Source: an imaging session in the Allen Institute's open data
# A surface ensemble that fades with repetition, and a deeper band that prefers slow running, in mouse visual cortex

A mouse watched the same 81-second film twenty times in a row. Its primary visual cortex reported the film about as accurately on the last showing as on the first. Yet a few dozen cells near the surface, which rose and fell together, lost a fifth of their calcium signal as the film repeated. When different films returned, they regained it within a minute or so.

They were one of three small groups that stood out among 3,394 neurons recorded together, and each group had its own depth. About 240 µm down lay a band of cells that were several times more active when the mouse slowed than when it ran fast. At about 330 µm, two dozen cells tended to be most active when the surface group fell quiet. Each group made up only 2–3% of the population and would be easy to miss in an average.

## The circuit and the experiment

Primary visual cortex is built in layers. Signals from the eye arrive through the thalamus, most strongly in layer 4. They pass up to layers 2 and 3, and on to layer 5, which sends much of the output to the rest of the brain. Layer 1, at the surface, holds few cell bodies, nearly all of them inhibitory. They sit among the dendritic tips of deeper neurons, where feedback from other areas and arousal-related inputs arrive. They are well placed to set how much that context influences the cells below.

The mouse was an adult female whose excitatory and inhibitory neurons alike carried the calcium indicator jGCaMP8s, concentrated in their cell bodies. Eight stacked planes, each 400 µm wide, were imaged about 9.5 times a second at depths of 51 to 374 µm. The top plane had the sparse look of layer 1. The planes from 84 to 240 µm probably span layers 2 and 3, and 288 µm is probably layer 4. Cell bodies grew larger at 329 and 374 µm, suggesting the start of layer 5. No marker confirmed these layers or any cell's type.

The session was passive, with no task or reward. The mouse saw 28 different films over 26 minutes, then one film looped for 27 minutes, then 27 more films over 24 minutes. It was an eager runner. It kept its disc moving 89% of the time, typically at 35 cm/s, and covered about 1.4 km. The session therefore describes an active cortex, interrupted by mostly brief pauses.

Two measures of activity appear below. Fluorescence, a cell's brightness above the surrounding glow, includes its sustained calcium level. Calcium events are the brief rises above that level, which mark spikes or bursts and are summed by size. The films themselves were not available for study, and neither were pupil size or eye position.

## 1. Every depth follows the film, and the code holds steady

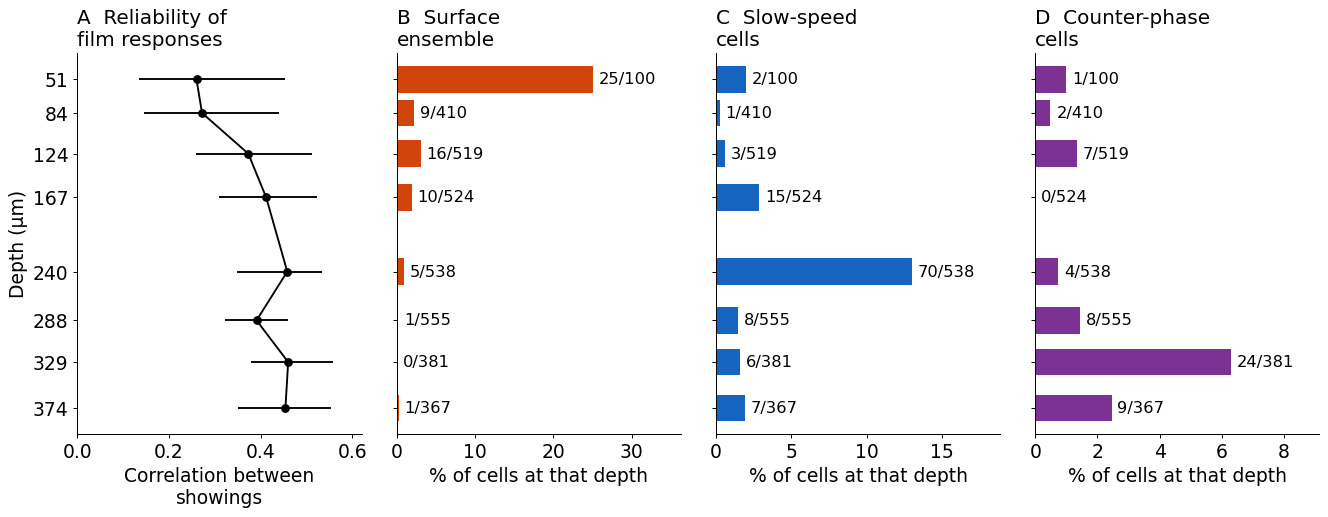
Virtually every cell followed the looped film more consistently than chance. For the typical cell, two showings produced responses that correlated at 0.40. Reliability was lowest in the top two planes, at 0.26–0.27, and ranged from 0.39 to 0.46 at 167 µm and below (panel A shows medians and the middle half of cells). Much of that gap came from dim cells, whose signals are noisier. Among the brightest quarter of cells, reliability was 0.41–0.54 at every depth, with no peak in layer 4. Responsiveness is known to increase from upper layer 2 to layer 4 (O'Herron and colleagues, eNeuro, 2020), but here such a gradient is hard to separate from signal strength.

Together the cells were far more precise than any one of them. Their pattern on a single showing identified the correct half second of the film, out of 162, on 92% of occasions. That pattern drifted only a little. At matched running speeds, consecutive showings correlated at 0.48, and showings at least 20 minutes apart at 0.43. Patterns from the first three showings still identified 84% of the moments in the last five. Patterns from the three showings just before them did barely better, at 86%.

The other three panels show where the three minority groups lay.

## 2. A scattered set of surface cells rises and falls together

Most neurons were active in sparse bursts and had little in common with one another. In the opening block of films, however, 67 cells formed a tightly correlated cluster, called here the surface ensemble. Sixty of them lay at 167 µm or above. They made up 25 of the 100 cells in the layer 1 plane, 2–3% of cells in the next three planes, and just one of the 748 cells in the deepest two.

The grouping lasted. In the final block of films, two members typically correlated at 0.38, against 0.02 for other upper-layer pairs. Members more than 300 µm apart still correlated at 0.32, so light leaking between neighbours cannot explain it. They also shared their departures from the usual response to the looped film. These correlated at 0.26, and at 0.21 once running was allowed for.

The members fluctuated continuously rather than in isolated bursts, and were about 1.7 times as bright as their neighbours. Their response across the film resembled the average of all the other cells, with a correlation of 0.73. Their events roughly doubled 0.2 seconds after one film cut to the next, much like the 1.7-fold rise in other cells. When the last film ended, all 67 dimmed.

Position, continuous activity and broad responsiveness all suggest inhibitory interneurons that pool many inputs. Neurogliaform cells in layer 1 and VIP-expressing cells just below are natural candidates. Shared input could bind them together, as could the electrical junctions that are known to link many interneurons. These identities are inferences from how the cells behaved.

## 3. The ensemble sinks with repetition and recovers with change

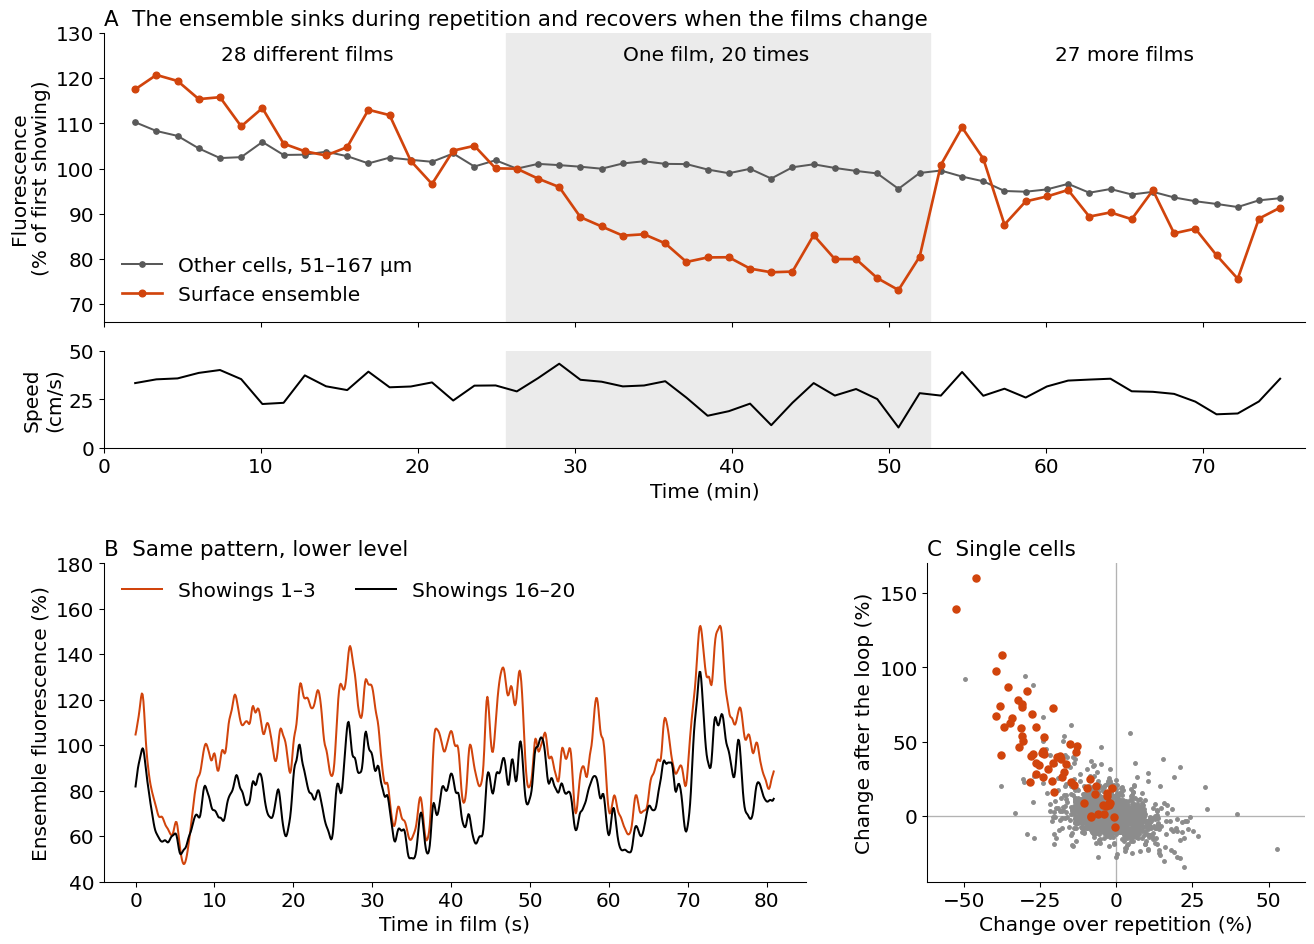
The ensemble was defined by its activity before the loop began. Between the first three showings and the last five, its fluorescence fell by 20%, and all 67 members declined. The fall had a time constant of about five showings, or six minutes. The ensemble kept its pattern of peaks and troughs, with a correlation of 0.83 between early and late showings, but the peaks lost the most. The other cells in the same planes dimmed by only 2%.

Then the loop ended. Over the next four minutes the ensemble was 36% brighter than in the previous four, and 63 of its members rose. No comparable rise elsewhere in the session exceeded 7%. Within the first 81 seconds it was already back at the level of the first showing, while its neighbours' fluorescence had hardly changed. After four minutes it slipped back, averaging 88% of that level thereafter. The effect was strongest in layer 1, where the typical member fell by 26% and rebounded by 51%. The seven members lying below 200 µm rebounded by 9%. They had fallen by only 4%, though in planes that brightened by about 5% during the loop.

Running explains part of this. The mouse slowed during the loop and sped up afterwards, and the ensemble was more active during running. At matched speeds, though, the fall was still 13% and the rebound 26%. A hundred other upper-layer cells that followed running at least as closely typically rebounded by only 5%. Bleaching or a shift in focus would not restore these cells while sparing those between them. Decline alone was not special to repetition, since the ensemble also lost about a fifth during the opening block, when its neighbours lost 9%. But the loop held it about 15% below what the session-long trend and running predicted. Nor was the looped film simply a weak stimulus. On its first showing it drove the ensemble about as well as the preceding films had.

Two results limit the claim. First, the ensemble was not alone in adapting. Its film-locked swings shrank by 30%, but those of its neighbours shrank by 22%. The average fluorescence of a sparsely active cell hides such a change. Second, at matched speeds the ensemble's brief events did not fall with repetition; they rose by 13%. After the loop they rose by about 45% in its layer 1 members, but far less in the ensemble as a whole. What sets these cells apart is mainly their sustained calcium level. That probably reflects steady firing, but spikes were not recorded.

Other work offers precedents. In auditory cortex, layer 1 interneurons that express NDNF respond less to sounds repeated without fear learning, and more to sounds that predict a shock (Abs and colleagues, Neuron, 2018). In visual cortex, VIP cells are driven by novel images and suppressed by images made familiar through training (Garrett and colleagues, eLife, 2020). This session suggests that a related change can build within minutes, without any task.

One plausible mechanism is that the synapses carrying this particular film weaken with use, leaving those for other films fresh. Another is that a feedback or neuromodulatory signal of interest wanes and then returns. With only one loop and no pupil measurement, the session cannot separate memory for the film from a form of arousal that running does not reveal.

## 4. Running lifts most of the column

During the same moments of the looped film, cells produced 37% more event activity when the mouse ran than when it stood still, and 76% of cells shared that preference. The surface ensemble's events more than doubled. Running was also tied to the largest fluctuation that cells shared from one showing to the next. This fluctuation moved 92% of cells in the same direction and correlated with speed at 0.65. Even so, it accounted for only about 4% of their variability.

The gain in information was modest. Over the last ten showings, the population identified the film moment 92% of the time during running and 88% during pauses. The boost from locomotion is well known, and is usually attributed to neuromodulators, local disinhibition and stronger thalamic drive. Here it reached every plane, raising events by 32–65% at seven depths and by 21% at 240 µm. That shortfall came from a minority of cells. The rest of the plane gained about 50%.

## 5. A band at 240 µm prefers slow movement

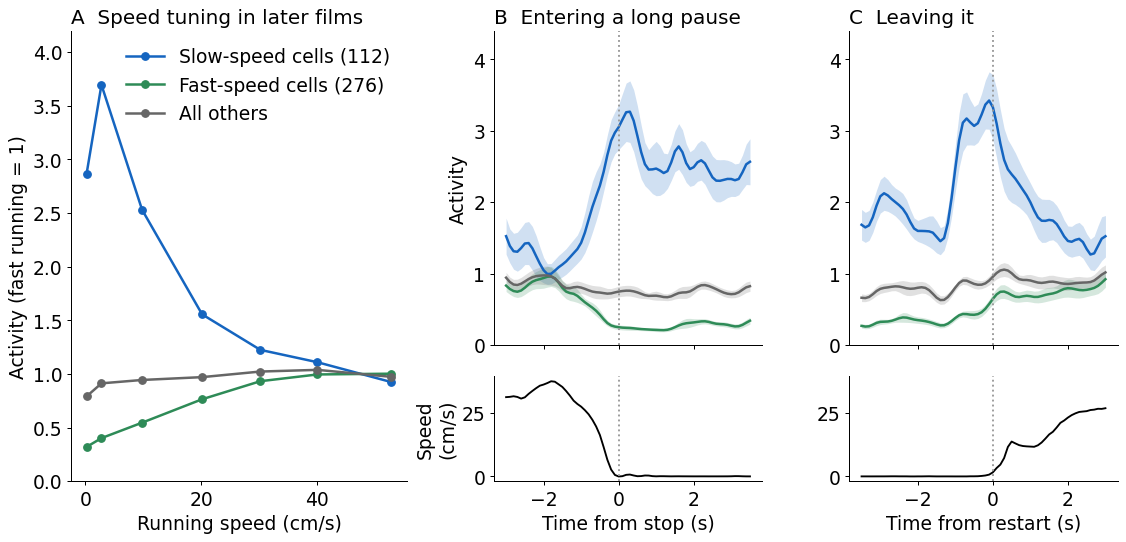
That minority had the opposite preference. Across the column, 112 cells became clearly less active as the moving mouse sped up, for the same moment of the film (a correlation with speed below −0.15). Seventy of these slow-speed cells lay at 240 µm, where they made up 13% of the population. They made up 3% in the plane above and 1.4% in the plane below, only 48 µm away. The 276 cells with an equally clear preference for fast running were spread through all depths.

The preference carried over to entirely different films. In the final block, slow-speed cells produced 3.7 times as much event activity at 1–5 cm/s as above 35 cm/s, and 2.9 times as much at a standstill. Every one of the 112 was more active at slow speeds than at fast ones.

They were not simply cells of rest. In the 19 pauses lasting at least five seconds, they surged as the mouse stopped, to 2.9 times their fast-running level. They sagged to 2.0 in mid-pause. In the last second before running resumed they climbed again, to 3.2, beginning about half a second before the disc stirred. This second rise appeared in 14 of the 19 pauses, but it was not theirs alone. Fast-speed cells rose by a similar proportion from a much lower level, and the remaining cells by a quarter. During the loop, part of the rise also appeared at the same film moments on other showings, so a change on the screen may both excite the cells and set the mouse off.

Movement of the brain under the microscope is an unlikely cause of the speed preference. The cells produced ordinary calcium transients, were scattered among cells with the opposite preference, and remained visually selective. Slowing added about three times as much signal during a cell's preferred film moments as during its poor ones. Speed thus scaled their visual responses.

Neurons that prefer low or intermediate speeds are known in visual cortex (Christensen and Pillow, Nature Communications, 2022). What stands out here is their concentration near the probable floor of layer 3. One guess is that they receive two opposing signals: excitation whenever the animal is alert or about to move, and inhibition that grows with speed. That would account for their peaks at both edges of a run. Such inhibition might serve to discount the image motion expected from running, but testing that would need a scene that moves with the mouse.

## 6. A few deep cells favour the other parts of the film

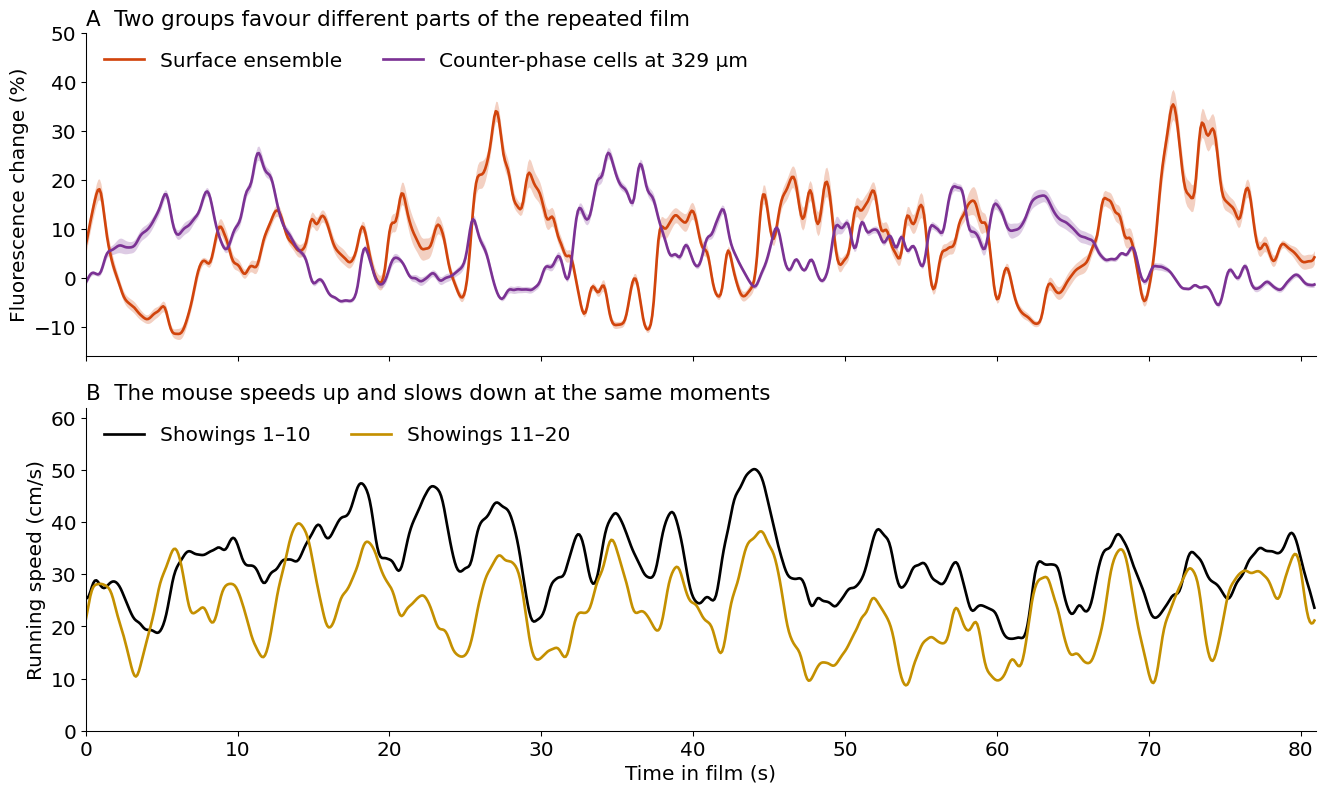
In the opening block, 55 cells moved clearly against the surface ensemble, with correlations below −0.2. Twenty-four of these counter-phase cells lay at 329 µm, where they formed 6% of the population. They formed 2.5% at 374 µm and no more than 1.4% at any other depth. In the final block, 23 of the 24 were still opposed to the ensemble, though weakly, at a typical correlation of −0.17. Twenty remained so even without correction for background glow, which can create false opposition.

During the looped film they filled the ensemble's silences (panel A). The two groups' average responses correlated at −0.49, and the figure was the same during fast running alone. When the first film began, 19 of the 24 dimmed while most of the cortex brightened, though the mouse also slowed sharply then. When the last film ended, 18 brightened, against 23% of other cells. Each of those transitions happened only once.

It is tempting to conclude that the surface ensemble inhibits these cells, but the session neither shows this nor rules it out. On showings when the ensemble was more active than usual at a given moment, the counter-phase cells were slightly more active too, with a correlation of +0.17. That link vanished once running was allowed for. They did join the brief general burst at cuts between films. The opposition mainly follows what was on the screen, whichever circuit produces it.

They may prefer blank or low-contrast scenes. Cells suppressed by contrast are a long-recognised minority in the visual system, and in mouse cortex many are VIP interneurons (Millman and colleagues, eLife, 2020). The concentration near the probable top of layer 5 hints at an additional, deeper population. Without the films, their preferred feature remains a guess.

## 7. The film nudges the mouse's running

Nothing the mouse did affected the screen, yet its running followed the film (panel B above). The moments that were slowest and fastest in one half of the showings averaged 23 and 36 cm/s in the other half. The speed profiles of the first and last ten showings correlated at 0.63; random halves typically gave 0.50, and alternate showings 0.31. The pull was weak on any one showing. Two single showings correlated at only 0.09, though that exceeded all of 2,000 time-shifted comparisons.

The mouse was therefore still reacting to the film in the second half of the loop, when the surface ensemble had sunk to its low level. That argues against its having simply stopped looking. A plausible cause is a reflexive response to image motion or scene changes, which need not pass through this cortex at all. Running in turn did not dictate the cortical response to the film: the average speed profile and the average population response correlated at only 0.20.

## What the session suggests

In this one mouse, a steady description of the film coexisted with three signals concentrated at different depths. Cells near the surface followed overall visual drive, sank while one film repeated and rebounded when it changed. Cells near the floor of layer 3 were most active during slow movement and brief stops. A few cells near the top of layer 5 favoured the scenes that left the rest quiet.

Each of the two deeper groups rests largely on a single imaging plane, so their true thickness is unknown, and all three need confirming in other animals. Molecular identification would be the most telling next step. It would show whether groups that behave so differently are distinct cell types, or similar cells that receive different inputs.

